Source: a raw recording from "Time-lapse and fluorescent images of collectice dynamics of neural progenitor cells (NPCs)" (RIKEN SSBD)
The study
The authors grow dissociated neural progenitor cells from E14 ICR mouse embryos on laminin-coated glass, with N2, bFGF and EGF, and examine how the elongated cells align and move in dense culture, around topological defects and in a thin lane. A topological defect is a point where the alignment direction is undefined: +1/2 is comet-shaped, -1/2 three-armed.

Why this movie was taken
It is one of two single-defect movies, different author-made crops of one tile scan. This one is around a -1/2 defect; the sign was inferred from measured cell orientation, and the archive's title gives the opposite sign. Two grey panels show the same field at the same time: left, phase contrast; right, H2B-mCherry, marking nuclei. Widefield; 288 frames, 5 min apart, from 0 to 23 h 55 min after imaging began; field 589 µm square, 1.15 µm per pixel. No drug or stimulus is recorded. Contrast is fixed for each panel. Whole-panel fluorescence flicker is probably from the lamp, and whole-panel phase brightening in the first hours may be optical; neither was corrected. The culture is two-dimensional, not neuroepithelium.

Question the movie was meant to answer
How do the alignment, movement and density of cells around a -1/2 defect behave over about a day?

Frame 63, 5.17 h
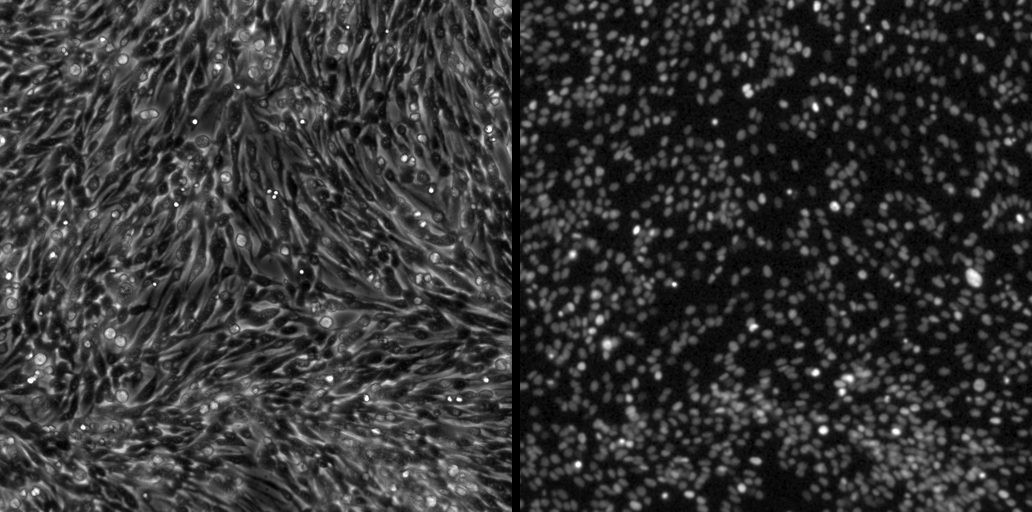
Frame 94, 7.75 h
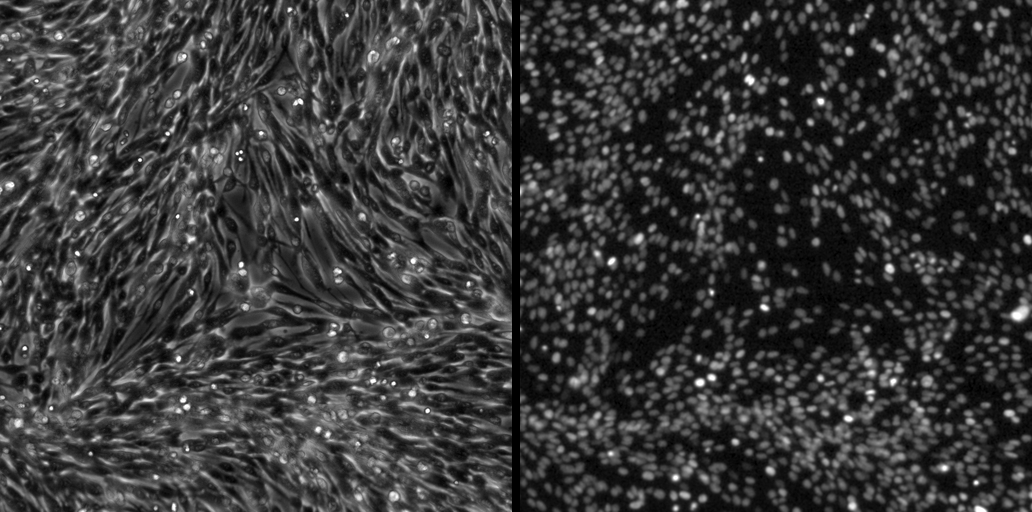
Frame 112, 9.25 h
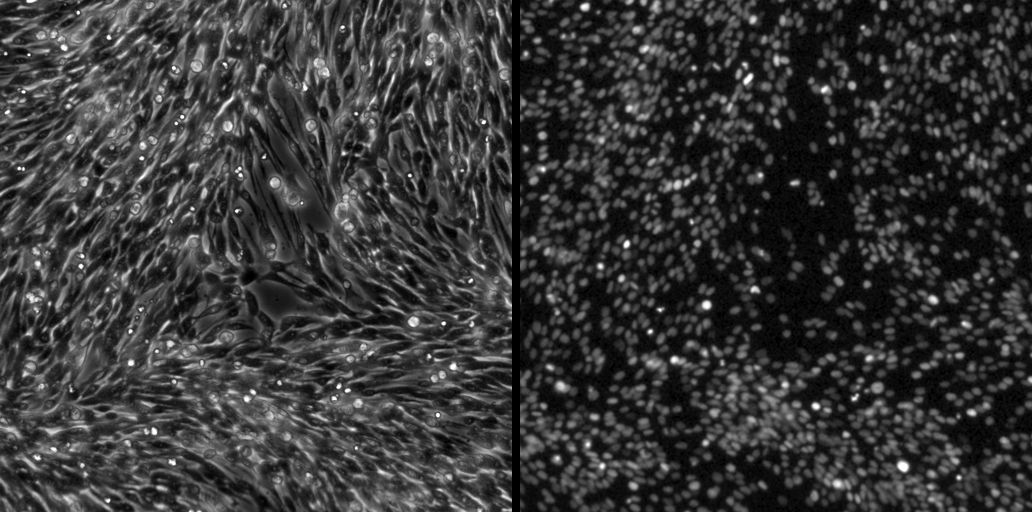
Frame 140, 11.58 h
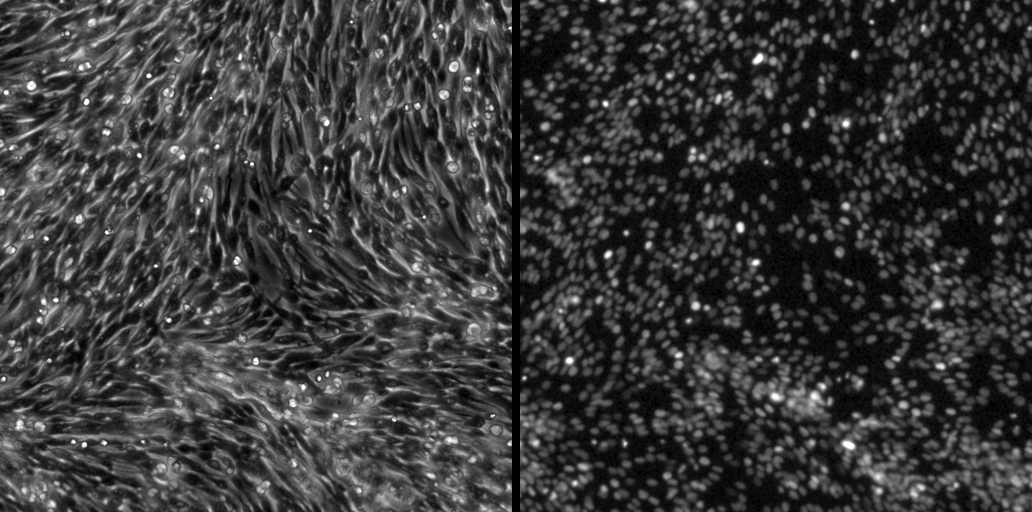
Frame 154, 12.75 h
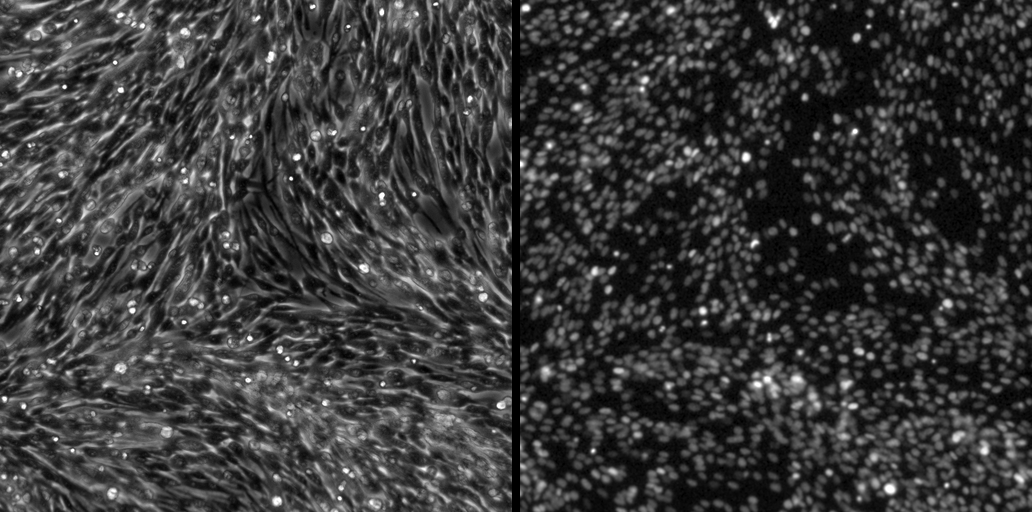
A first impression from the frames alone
The defect core repeatedly opens and closes, with openings rarely wider than about 70 µm. Frames: smooth, nucleus-free patches appear at the junction around 4.2-4.7 h (small), 8.25-10.4 h, about 15.25-15.8 h, 16.75-20 h, 20.8-21.9 h, 22.3-22.75 h and 23.2-23.5 h. The large ones reach similar widths (about 50-70 µm) before cells cover them. Established: earlier neural progenitor work describes depletion at negative defects, a mean effect. Inference: this looks like repeated failure and healing of a stretched sheet, with a size limit perhaps set by how far a spindle can reach. Late openings seem shorter-lived and more frequent as the field becomes denser, but cycles are few and sampling was selective.

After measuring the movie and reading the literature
Gaps open and reseal where cell alignments clash
In one crowded sheet of mouse neural progenitor cells, the point where three alignment directions meet twice opened into what looks like bare surface, for about one and three hours, and was covered again; why it opens is not settled.

Neural progenitor cells packed in a sheet line up like grain. At a -1/2 defect three grains meet. The first reader saw this meeting point repeatedly open and close. For one defect, that is partly right; the proposed cause is not established.

What is seen. After the seeding gaps fill, two openings at the core are beyond doubt: one from 9.2 to 10.3 h, and a triangular one from 16.8 to 19.7 h that reaches about 3000 µm2 and 79 µm across. The second matches the early bare gaps in brightness and texture, with nuclear signal at background, so it is probably bare substrate. A thin lamella cannot be excluded, least of all for the first opening. Smaller core patches number 2, 5 or 10 by threshold. Most patches are away from the core, some in aligned tissue, but both large ones are at it. Core events number 4 of 11, 7 of 19 or 12 of 41, against 0.8, 1.4 or 3.0 expected by area. The +1/2 field had none at its core, but few anywhere, so that comparison is weak.

What fails. The largest opening is late and long, so late openings are not shorter-lived. Two events cannot set a size limit.

What is untested. There is no force measurement, membrane label or second -1/2 defect. The core is sparser than control sites (25.5 against 35.1 nuclei). In the second opening, two gaps merge as a bridging cell moves aside; in the first, an existing gap widens as cells part. I read this as traffic in a sparse core, at about even odds. Several results speak against it or limit it. Density did not fall in the hour before either opening, and the low count during the second is mostly the hole itself. Outflow was exceptional before the first opening (0 of 74 sites higher) but ordinary before the second (12 of 74). The radius can jump within minutes, so release of tension remains a serious rival, though merging gaps also give such jumps. Core patches were commoner than at equally sparse places, from few events. Local death is not supported: bright bodies were not enriched.

What is known. Later papers credit the source work with depletion at negative defects. A model describes holes near defects that form, heal and re-form. The source paper could not be read. What remains is a small addition: at one -1/2 defect, depletion went as far as apparent exposure of the substrate, twice, and reversed. The authors chose this crop around the defect, so how typical it is needs many -1/2 defects.

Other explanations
1. Failure and healing of a stretched sheet (about 30%). For: straight, taut-looking processes across B and its triangular outline; the segmented radius rises fast, A from 0 to 21 µm in 15 min, B by 8.7 µm in one 5-min frame, and shrinks more gradually in B. Against: the frames show existing gaps widening or merging around a bridging cell, not a confluent layer tearing. Cell release under tension and cell crawling cannot be separated here.

2. Ordinary openings of a loose layer, not defect-specific (about 15%). For: 7 of 11 to 29 of 41 events lie off the core, including slits up to about 760 µm2 in aligned tissue. Against: both large events are at the core, and core events exceed area expectation at every threshold.

3. Thin lamella, not bare substrate (about 10% for B, higher for A and small patches). Against for B: optical match to seeding gaps. No membrane label.

4. Local cell death clears the core (about 3%). Phase-bright bodies within 90 µm of the core are not enriched: 0.6-0.8 per frame before A and B against site medians 1.3-1.8. Some round cells sit at the gap edges.

5. Artefact (<3%). The data are unaveraged frames; phase and H2B agree in B, frames evolve continuously, none repeat. The crop was chosen by the authors around this defect, so selection can inflate how typical it looks. Segmentation produces the apparent jumps when gaps merge.

(Rivals overlap.)

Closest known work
Nearest: PMC13469578 (opened in passages). Phase-field model in which active monolayers form holes near defects that grow, shrink, annihilate and re-nucleate; it cites experiments on soft substrates. Same: defect-linked, healing holes. Differs: simulation/epithelium, +1/2 pairs with spiral flows, high friction suppresses holes; here spindle cells at a stationary -1/2 core on glass.

PMC10372565 (opened in passages): lower fibroblast density at imposed -1 defects; says depletion in other cell types is migration-driven. Differs: averaged, imposed; no transient openings in the passages read.

PMC12247727 (opened in passages): gliomas, 11% lower density and about 30% more apoptosis at -1/2 defects; averaged.

PMC10019763 (opened in passages): myoblast bilayers at +1/2 defects.

PMC13594122 (opened in passages): myoblasts, no significant density change near defects early on.

PMC11525174 (title and opening only): rupture of epithelial monolayers.

Left as new: direct sight, at one defect, of a depleted -1/2 core opening and resealing twice.

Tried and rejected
A wider texture filter missed small patches (replaced). A combined run timed out without output (split into 32, 33). My first version said the openings are slow and density troughs support cell loss; frame-by-frame radii and density corrected for open area contradict both, so they were withdrawn. Outflow as a general precursor was rejected (1 of 2 openings). Size cap and shorter late lifetimes were rejected. Death near the core was tested by bright-body counts and not supported.

